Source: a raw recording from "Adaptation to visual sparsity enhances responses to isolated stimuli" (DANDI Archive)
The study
The authors image genetically targeted neurons of the motion-vision pathways in the optic lobe of living, head-fixed Drosophila viewing light and dark patterns, and ask whether and how these cells adapt to stimulus sparsity (contrast changes rare and isolated, or dense).

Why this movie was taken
It is one of many recordings in the collection, which covers several cell types, and was not chosen for what it shows. A subset of direction-selective T4/T5 neurons (SPARC labelling; R59E08, R42F06, nSyb-PhiC31) expresses the calcium sensor GCaMP6f (brighter = more calcium). Female, 2-7 days old; one two-photon plane, 930 nm excitation. Top: fluorescence. Bottom: change from each pixel's clip median (grey none, white brighter, black dimmer). First minute of 17 min: 195 frames, each averaging 4 raw frames, about 0.31 s apart at the stated 13 frames/s (the file also gives a conflicting 3). Background subtracted, smoothed, fixed contrast; no motion or bleaching correction by the clip's makers, though the authors had motion-corrected it. Stimulus identity and times, scale and orientation are not recorded. Speckle is photon noise; paired black and white edges may be motion, faint stripes stray stimulus light.

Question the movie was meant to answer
Does calcium in the labelled T4/T5 neurons change during visual stimulation, and if so where, when and in which direction?

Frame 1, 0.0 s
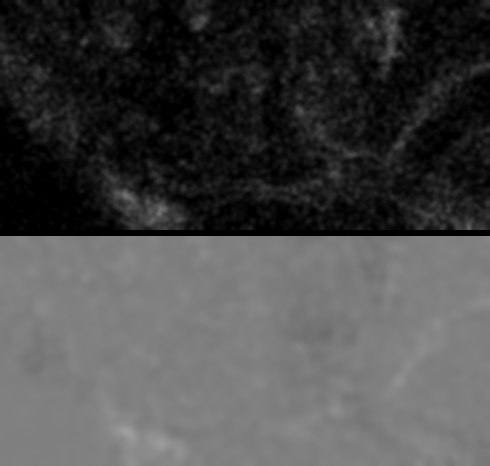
T4 and T5 neurons are the fly's first direction-selective cells, and at this first moment the labelled ones sit near a low calcium level. In other work, T4 dendrites in the innermost medulla layer compute motion of brightening edges and T5 dendrites in the first lobula layer motion of darkening edges. Each cell compares inputs from neighbouring points in visual space, and its axon ends in one of four lobula plate layers, sorted by preferred direction. Depolarization opens calcium channels, so GCaMP6f reports activity, though slowly and less faithfully for inhibition. SPARC labels only a subset, so signals can come from few cells and small patches of visual field. The experiment asks whether their responses depend on how rare or dense contrast changes are.

Here the GCaMP6f signal is faint and patchy: thin curved bands, probably neurite layers or tracts, a short bright process, and a brighter cluster at the tissue edge that could be terminals or cell bodies. Which neuropil is which cannot be settled without orientation. The edge cluster and one curved band lie slightly above their clip medians, and a patch between them slightly below. That could mean modest ongoing calcium differences, later bleaching or a small plane shift; one frame cannot show a response.

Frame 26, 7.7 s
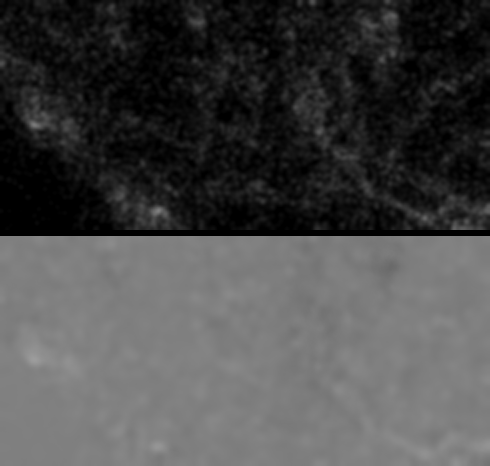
A short stretch of one labelled neurite, or a few packed together, probably had a brief calcium rise. It was at baseline at the start, brightest at 0.6-1.5 s, weaker by 2.5 s and indistinct by 5 s, with at most a faint return at the same place near 6.5 s. One short segment lighting while most neighbours stay flat would fit T4/T5 cells, each of which sees only a small patch of visual space. GCaMP6f usually decays within about a second, so a signal lasting over 2 s would need repeated or sustained input.

The segment is not isolated: by 3.7 s it runs unbroken into an oblique tract below it, and that tract and the far corner rise modestly and stay up for a few seconds as the segment fades, so a weak signal may be shared along one path. Meanwhile the curved band beside it fades, and the edge cluster dims while a patch farther along the edge brightens by 7.7 s. Such linked changes could also come from a small plane shift. It now looks likelier for the initial edge-cluster and band differences than slow bleaching. Without stimulus times, none of this can be called a visual response.

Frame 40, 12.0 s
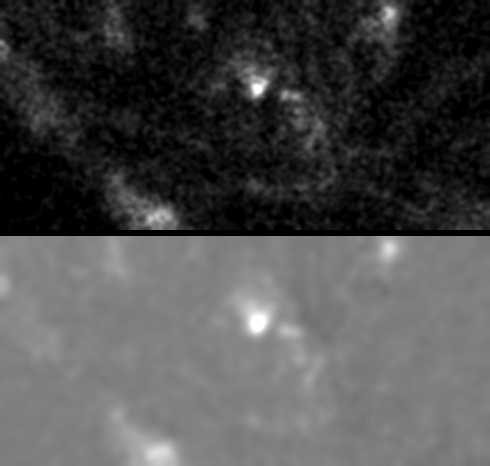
Individual labelled T4/T5 neurons, or small groups of them, now show clear calcium rises, one place after another. A compact spot near the upper border brightens by 9.2 s, sags near 10.2 s, then climbs steeply to a peak at about 11.1 s, which suggests two inputs in succession. Far from it, a thin process with a small swelling at its end brightens faintly at 10.2 s and strongly at 11.1 s; one frame later, at 11.4 s, the paired blob beyond that swelling flares much more strongly, then falls almost to baseline by 12.0 s. Neighbouring structures barely change as it appears, so calcium influx explains it better than a plane shift. The process leading the blob by about 0.3 s would fit one cell seen first in its neurite and then in its terminal or dendritic tuft, or two cells driven in turn.

By 12.0 s a central spot and a beaded neurite beside it have lit up. The edge cluster brightens too, while oblique bands elsewhere fade, so some of this last change may be a focus shift. Staggered, local rises would fit cells viewing different points, perhaps driven by isolated contrast changes, but spontaneous activity remains possible.

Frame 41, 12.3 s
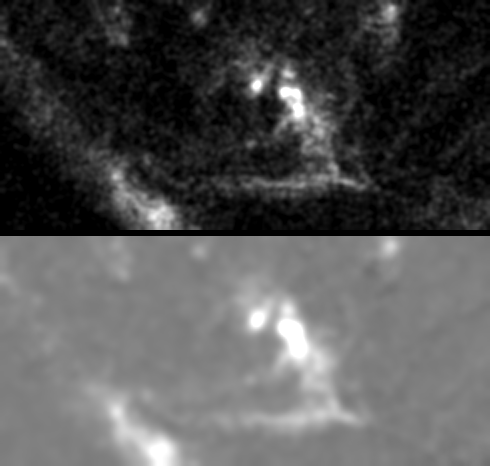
Calcium has risen within a single 0.3 s frame along what looks like a connected set of labelled T4/T5 neurites. The beaded neurite, only faint at 12.0 s, is now as bright as the central spot beside it. A side branch, a loose mesh below it and a long thin fibre meeting the mesh at an angle have also appeared. The edge cluster, toward which the fibre runs, has doubled its gain over the same step. Swellings continuous with a mesh, a thin fibre and a patch at the tissue edge would fit one active cell, or a few, seen from arbor through connecting neurite to another ending or cell body, though these cannot be told apart here. Such a rise is within GCaMP6f's speed, but too fast at this frame rate to show which part led.

The central spot stays bright in place, and few structures darken, so sideways motion is unlikely. A small focus shift may still contribute, since the spot tightens as a thin process appears beside it. The beads' and edge cluster's strong rises are the best evidence for calcium entry; the fibre's appearance is weaker evidence.

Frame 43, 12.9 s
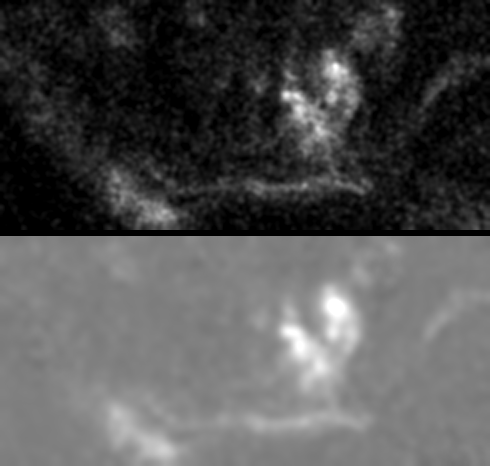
Calcium signal is now passing between neighbouring T4/T5 neurites. The central spot loses much of its signal by 12.6 s and is nearly gone by 12.9 s, the beaded neurite stays bright until 12.6 s and then dims, and a second branched arbor on its far side appears at 12.6 s and is brightest at 12.9 s. Successive rises in adjacent cells would fit an edge crossing neighbouring points in visual space, since these neuropils are retinotopic, and the falls are within GCaMP6f's usual decay.

A drifting focal plane could also alter which parts are seen: the mesh changes texture, the fibre narrows and can be followed closer to the dimming edge cluster, and a distant curved band appears. Yet the tissue hardly moves in plane, and spot, beads and second arbor each rise from baseline and fall on their own time course, which favours separate calcium rises. The two arbors seem to converge near the long fibre, so they may instead be parts of one cell.

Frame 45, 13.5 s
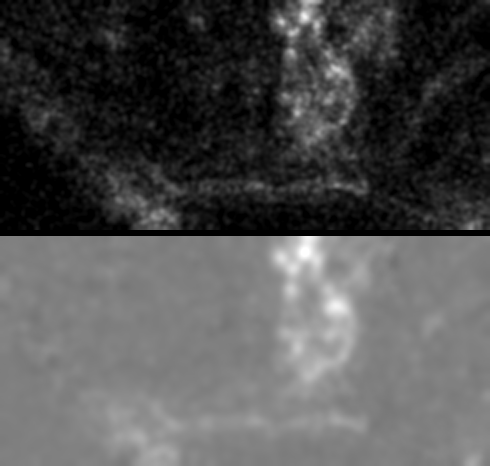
Calcium has now risen in a further part of the labelled T4/T5 neurites while the two earlier arbors decline. At 13.2 s two thin strands run from the long fibre up toward the two branched arbors, which would fit branches splitting from a shared neurite. By 13.5 s the strands are lost, the arbors have dimmed into a loose ring of small swellings, and a bright beaded cluster has appeared beyond them at the upper border, joined to the ring by a thin beaded process.

The cluster climbs from near baseline within one frame while the tissue stays in place, so calcium entering another part of the arbor, or a neighbouring cell, is the likelier cause. Spot, beads, second arbor and border cluster have thus brightened one after another over about 1.5 s. The changing texture of the ring, the lost strands, the fading distant curved band and a brighter far corner patch leave room for a focus change too, and the frames cannot show whether the sequence runs through one arbor or through several intertwined cells.

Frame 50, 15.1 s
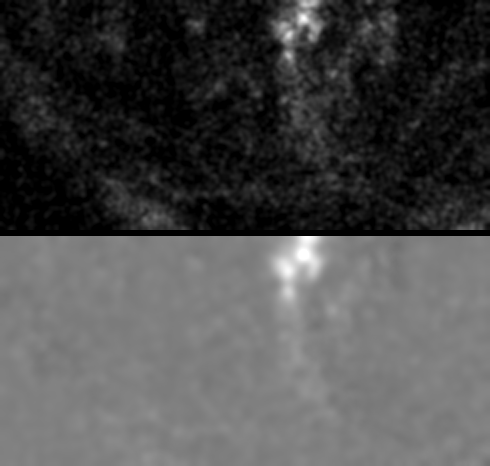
Calcium is falling back across most of the labelled T4/T5 arbor while one part stays high. The ring of swellings fades step by step from 13.5 s and is only a trace by 14.8 s. The long fibre and the edge cluster follow together, the fibre thin but traceable at 14.2 s and nearly lost by 15.1 s. A smooth fall, halving in about a second, fits calcium being cleared after input stops, blurred by GCaMP6f's own decay.

The border cluster and its short beaded stalk instead strengthen to a peak at about 14.2 s and are still bright at 15.1 s, with much the same shape. Outlasting GCaMP6f's usual decay, this signal probably reflects continuing or repeated input. The differing time courses suggest a separate cell or compartment, weakening the single-arbor reading.

Focus may still waver, since the distant curved band briefly sharpens at 14.2 s, so some fading, especially of the thin fibre, may be optical.

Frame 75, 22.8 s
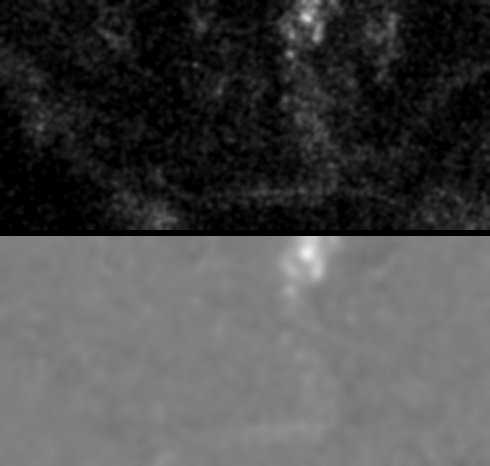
The T4/T5 cell or cells forming the border cluster have probably completed one calcium episode and begun another. The cluster falls to a weak trace by 16.3 s and to baseline by 17.5 s, consistent with input ending and calcium being cleared. It stays quiet at 19.1 s, returns faintly at 20.3 s, is bright again at 21.5 s, peaks near 22.2 s at about two thirds of its earlier height and is declining by 22.8 s. Recovery of nearly the same shape, while neighbouring bands change little, favours renewed input over focus alone. A recurring stimulus could do this, but so could spontaneous activity.

A small spot beside the stalk follows its own course, rising modestly by 20.3 s while the cluster is still weak and returning to baseline as the cluster brightens, so it may be another cell.

At 21.5 s a faint process extends from the stalk, and by 22.8 s the long fibre reappears at its far end without the ring. The fibre may therefore serve the cluster, so the separation I inferred at 15.1 s is less secure. Paired light and dark edges at 21.5 s mean movement may still affect these thin processes.

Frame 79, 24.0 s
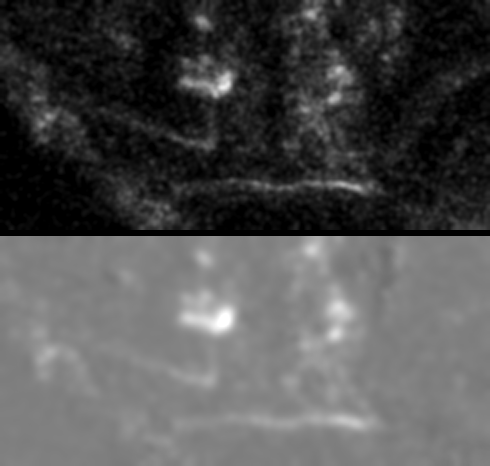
Two sets of labelled T4/T5 neurites now show abrupt calcium rises, one frame apart. By 23.7 s the long fibre is bright, together with the mesh beside it and a paired cluster of swellings beyond, as the border cluster weakens. An oblique strand already joined mesh to fibre at 23.1-23.4 s, so the fibre more likely serves the mesh than the border cluster, contrary to my 22.8 s suggestion.

At 24.0 s a separate compact tuft flares from baseline, with a smaller spot beyond it near the upper border and a thin process that bends sharply and heads for the tissue edge, where a looped patch also brightens. The first fibre and its arbor stay largely in place across this step, which favours calcium entry in the tuft over a focus shift, although paired light and dark edges show some movement. Tuft, bent process and edge loop may be parts of one cell, joined by its neurite, but continuity to the loop is unproven. Near-synchronous rises would fit a shared stimulus, though its timing is unknown.

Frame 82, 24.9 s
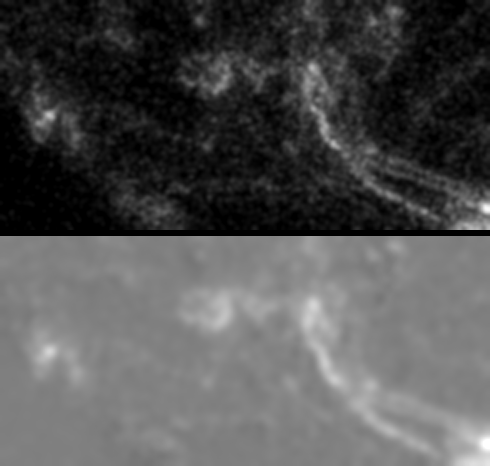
Calcium signal now fills a different set of labelled T4/T5 neurites as the previous pair decays. The compact tuft peaks at 24.3 s, when an adjoining swelling lights up and the border cluster briefly recovers, then fades in place; by 24.9 s the tuft and its bent process keep less than half their gain and the long fibre is nearly lost. These falls fit calcium clearance after brief input. The edge loop still holds most of its peak, so it may be a compartment with slower calcium clearance or another cell.

A strand leaving the mesh, faint at 24.3 s, is a bright oblique neurite by 24.6 s. It passes the long fibre's end and, by 24.9 s, resolves into several strands reaching a very bright patch at the far corner. This could be a tract of several active cells, or the outgoing and returning processes of one. Calcium entry could produce it within a frame, but the strands' changing detail suggests a focus shift too. Because the neurite continues past the fibre, my 24.0 s mesh-to-fibre link may be only a crossing.

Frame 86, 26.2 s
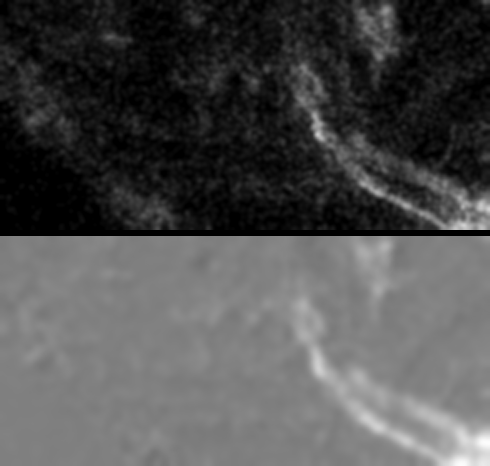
One set of T4/T5 neurites keeps its calcium signal while the previously active set returns to rest. The oblique neurite is brightest near 25.2 s and has lost about half its gain by 26.2 s, whereas the two roughly parallel strands beyond it go on rising to 26.2 s and the far corner patch stays near its peak. Rising for over a second on nearly the same course while other parts fade, they probably reflect continuing or repeated calcium entry rather than a passing focus shift, so I now give the shift less weight than at 24.9 s. The strands peaking after the neurite would fit either several active cells or outgoing and returning processes of one with slower clearance.

The compact tuft and its neighbouring swelling fade to near baseline by about 25.8 s, as expected when input stops. The edge loop drops sharply at 25.2 s and is only a trace by 26.2 s, so its lag behind the tuft is short and a special slow-clearing compartment is unnecessary.

Near the upper border, a patch with a tapering stalk rises from 25.8 s. It lies at the compact spot active near 11 s, well apart from the border cluster, which is now at rest, so this second border cluster is a different cell or compartment. The mesh end dims and loosens, though a small sideways movement contributes.

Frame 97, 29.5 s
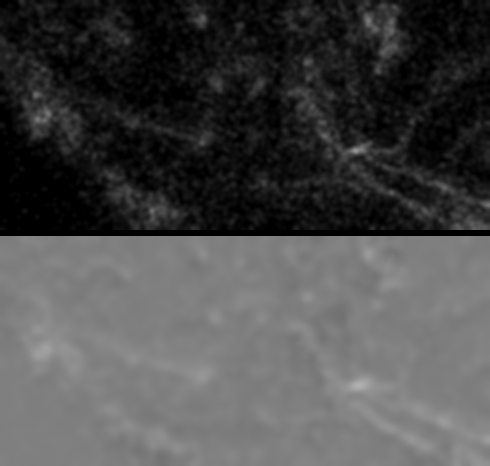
The oblique T4/T5 neurite and its two parallel strands are losing calcium together, over about 3 s. All dim along their length, as does the far corner patch, and they remain weakly traceable at 29.5 s. The strands take nearly 2 s to halve, slower than GCaMP6f's usual decay, so input probably tapered or calcium cleared slowly. Their shared course fits a common source.

From 26.8 s a short bright segment links the two strands where they meet the neurite from the mesh, and it keeps its place as they fade. In electron microscopy, a T4 cell's outgoing fibre and its returning axon run through the chiasm apart, often in different bundles (PMC6797552). This fork therefore tips my 26.2 s question toward one cell with two processes, although overlapping cells remain possible and the direction of each strand cannot be told here.

The second border cluster weakens, brightens briefly at 28.9 s, then dims, probably another calcium rise. At 29.5 s the edge loop and the bent process active with the tuft at 24 s gain modestly together, while the tissue keeps its position; since they are the same set as before, a weak calcium rise is likelier than a focus shift, and the tuft itself stays at rest.

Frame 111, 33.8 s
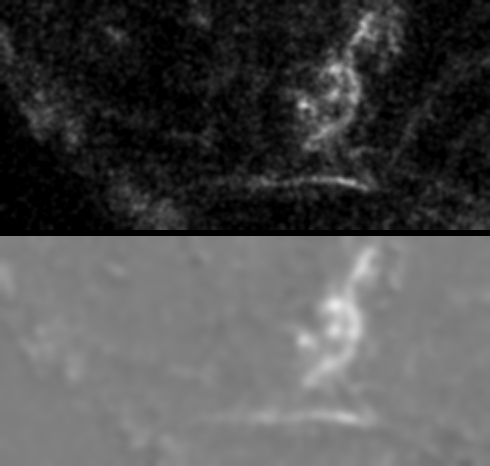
A labelled T4/T5 arbor has probably just had a strong calcium influx, after several quiet seconds. The parallel strands keep fading until about 32.3 s as calcium clears, while the short segment at their fork stays visible and strengthens modestly at about 31.5 s. From 32.3 s that segment runs on into the distant curved band, and at 32.9 s the near part of the band flares several-fold for one or two frames before fading by 33.8 s, as the segment is lost. Segment and band are therefore probably one neurite path, or two that meet, carrying a brief calcium rise.

The edge loop and its bent process brighten again from about 32.6 s, peak at 33.2 s and dim by 33.8 s. They also gained together at 24.0 and 29.5 s, so they probably belong to one active cell.

Between 33.2 and 33.8 s a looped, beaded arbor flares, with a strand rising from it to the second border cluster, and the faint long fibre becomes bright. Fibre and beaded arbor also lit together near 12-13 s, which favours one cell or co-driven cells, but a dark gap separates them here. Changing focus may add detail; the arbor's size and brightness favour calcium.

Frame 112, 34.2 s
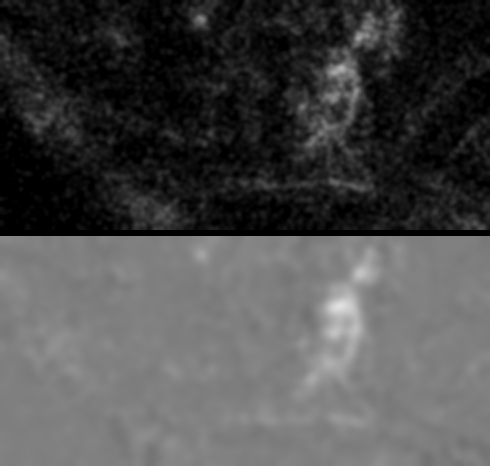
The T4/T5 arbor that flared at 33.8 s is probably one branching cell, or a tightly bundled few, now starting to lose calcium. As the long fibre dims sharply, two thin strands become visible between it and the arbor's base, one running almost straight and one at an angle. They bridge the dark gap I noted at 33.8 s, and similar strands appeared at 13.2 s, so that gap is better read as branches out of focus than as evidence for separate cells. A crossing neurite from another cell remains possible.

The arbor's core stays bright while the fibre and a swelling at its side fall within one frame. Thin processes can clear calcium faster than thicker ones, but the new strands and the arbor's altered texture show that a focus shift probably contributes. The rise at the second border cluster shrinks to a compact patch. Far from it, a small spot near the upper border brightens; it lit with the tuft at 24.0 s, so it may belong to that cell or a neighbour.

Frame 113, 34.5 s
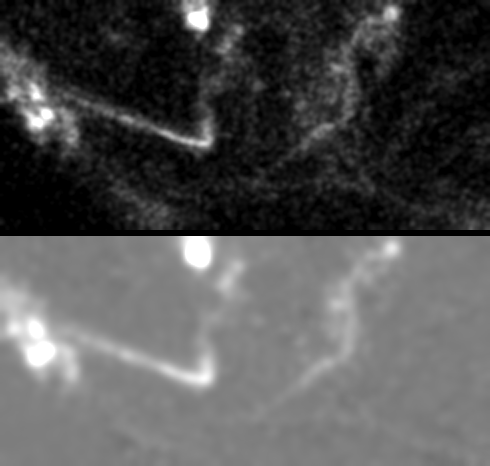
A second T4/T5 cell, or a few neighbouring ones, has probably been strongly driven while calcium falls in the arbor that flared at 33.8 s. The small spot near the upper border was already raised at 34.2 s and is now intensely bright. The edge loop and its bent process jump from near baseline within this one frame, far higher than at 24.0 s. The process is continuous from the loop to its sharp bend, then fades into a strand ending in a patch beside the spot. Dendrite, neurite and terminal of one cell would fit, and the spot's lead could mean the rise began there, but its link to the strand is not visible. The tuft that flared with this process at 24.0 s now gains little, so a different cell, or a different part of the same one, is driven.

The earlier arbor dims to a winding neurite whose tapering tail leaves at an angle while the long fibre is nearly lost. Focus has therefore probably shifted somewhat, and the fibre-to-arbor connection I favoured at 34.2 s is less secure. The spot and edge loop's large gains still favour calcium entry.

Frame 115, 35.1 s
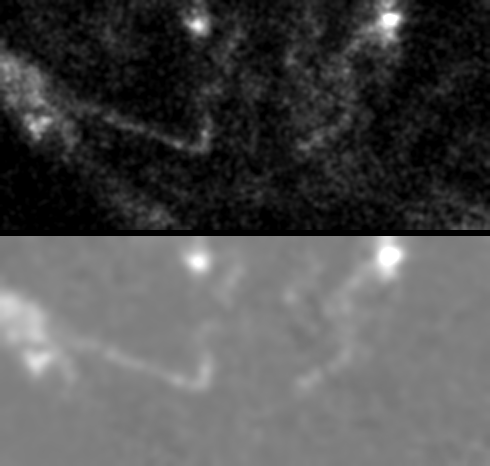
The T4/T5 neurites driven at 34.5 s are probably clearing calcium after a brief burst of input, while calcium climbs at a separate site. The spot, edge loop and bent process stay bright through 34.8 s, then all lose about half their gain within one frame. The shared time course fits one cell or co-driven neighbours, and the drop is within GCaMP6f's speed. However, these structures also move slightly in the same direction, so a focus change may exaggerate the fall.

At 34.8 s the strand beyond the bend sharpens and can be followed as it turns toward the patch beside the spot. This supports the bend-to-patch link, but a link to the spot is still unseen. The edge loop's signal also extends farther along the edge, perhaps into another terminal or cell.

The compact spot at the upper end of the winding neurite, in the second border cluster, rises stepwise while that neurite fades. This favours local calcium entry, in a separate compartment or another cell, over a uniform optical change.

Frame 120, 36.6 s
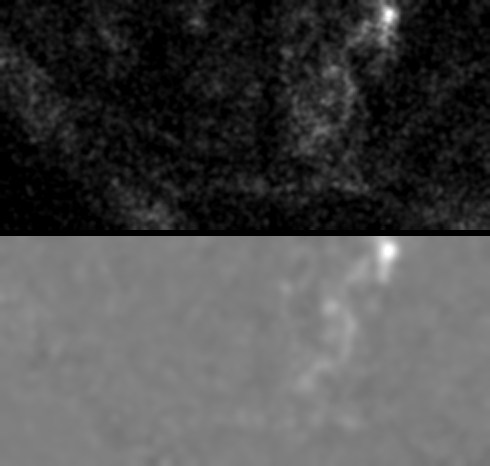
The T4/T5 neurites driven at 34.5 s clear their calcium and return to rest within about a second. The spot near the upper border, the edge loop and the bent process fall in parallel, halving about every 0.35 s: steeply by 35.4 s, to traces at 35.7 s and near baseline by 36.0 s. This smooth decay fits GCaMP6f after input stops. The edge cluster beside the long fibre stays steady meanwhile, so calcium clearance explains the loss better than focus. The parallel time courses still fit either one cell or co-driven neighbours.

The compact spot in the second border cluster stays bright throughout, only somewhat weaker by 36.6 s, probably through continuing input. At 36.0-36.3 s the winding neurite runs unbroken up to it, making a compartment of the same cell likelier than the separate cell I allowed at 35.1 s. The neurite alternates between a diffuse mesh and a sharp line, so wavering focus probably caused some of its earlier fading. A faint strand continues beyond its lower end at 36.3 s, perhaps toward the long fibre.

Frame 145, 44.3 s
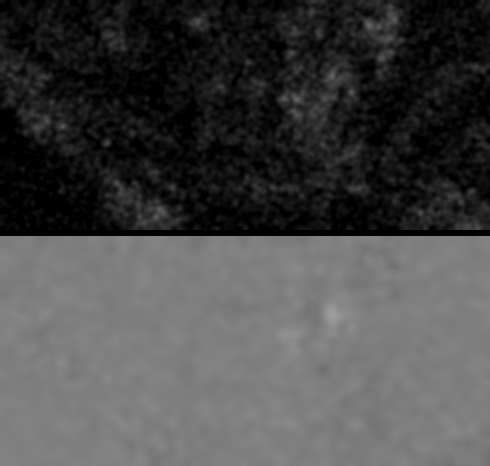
The T4/T5 arbor joined to the winding neurite probably receives one more brief calcium influx, then returns to rest. At 37.8 s the long fibre and a patch of swellings in the mesh are bright together, reaching their peak by about 38.5 s, while the compact spot of the second border cluster is still high. A thin strand runs from the mesh to the fibre's end and meets it at a sharp angle, with no visible continuation beyond. This makes the fibre-to-arbor link I called less secure at 34.5 s likelier again, although a crossing neurite is not excluded.

Calcium then declines at different rates: the fibre is weak by 39.1 s and near baseline by 40.6 s, while the swellings and compact spot remain traceable until about 41.8 s. Thin processes may clear calcium faster, but a decline this slow in the spot suggests tapering input. Steady edge structures argue against focus alone. The fibre shows briefly once more at 41.5 s, with the edge cluster slightly raised; this is either a small calcium rise or a momentary plane shift. The small mesh patch at 43.1 s, and the weak spot left at 44.3 s, are too faint to separate from a slight focus change.

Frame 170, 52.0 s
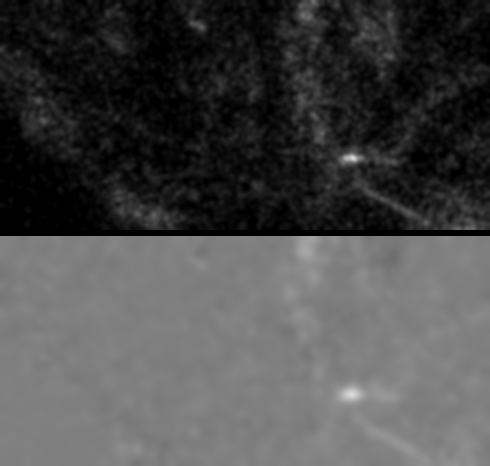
A strong calcium rise has probably returned to the T4/T5 neurites at the fork last active around 25-32 s, after briefer activity elsewhere. The mesh patch rises at 45.5 s and is gone by 46.2 s, just as the first border cluster and its stalk flare abruptly. That flare halves in about 0.4 s and is over by 47 s, far faster than the same cluster's fall after 14 s, so its earlier long signal probably reflected lasting input rather than slow clearance. The second border cluster brightens beside it at 46.2-47.4 s and fades by 49.5 s. By then a stretch of the oblique neurite, the fork and both strands toward the far corner are raised.

At 50.8 s the fork's short segment is intensely bright while the oblique stretch has dimmed. The segment is weaker at 52.0 s but still well above baseline, with one strand traceable. Its large gain beside steady edge structures favours calcium entry, although sharper thin processes suggest some focus change. The distant curved band is again faintly joined to the segment.

Four or five processes converge here, more than one simple dendrite-axon split needs, so my 29.5 s preference for one cell weakens; several crossing or bundled cells now seem as likely.

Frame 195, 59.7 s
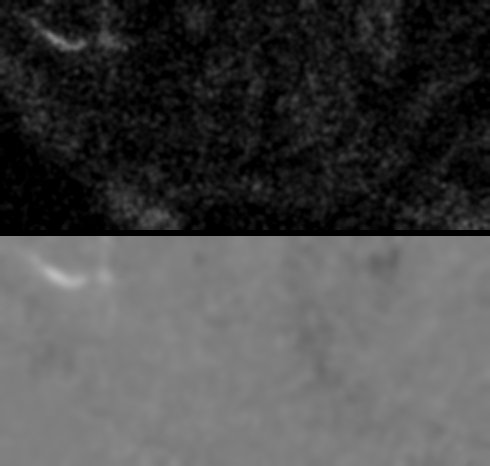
Calcium activity moves to other labelled T4/T5 neurites as input to the fork neurites ends. The fork's segment falls sharply by 53.2 s and is only a trace by 56.0 s, while a strand to the far corner remains traceable at 53.2 s, consistent with calcium being cleared.

The second border cluster, with its tapering stalk, begins rising at 52.9 s, is brightest near 53.5 s and fluctuates until about 55 s. It is weak from 56.0 s, with a compact upper part raised again near 57.2 s, and falls slightly below its median by 59.7 s. A signal this long and uneven outlasts GCaMP6f's usual decay, so input probably recurred. The first border cluster stays at rest.

A thin process is bright at 52.9-53.2 s, gone a frame later, and bright again at 59.7 s, each time with the patch at its end raised. It is the process that led the paired blob's flare at 11.1-11.4 s, well away from the bent process of 34.5 s. Two brief calcium influxes would fit renewed drive to that cell, although the blob itself barely responds, so this drive is weaker or reaches only part of it. The central band and both border clusters dim slightly at 59.7 s, so a small focus shift may accompany the second rise.

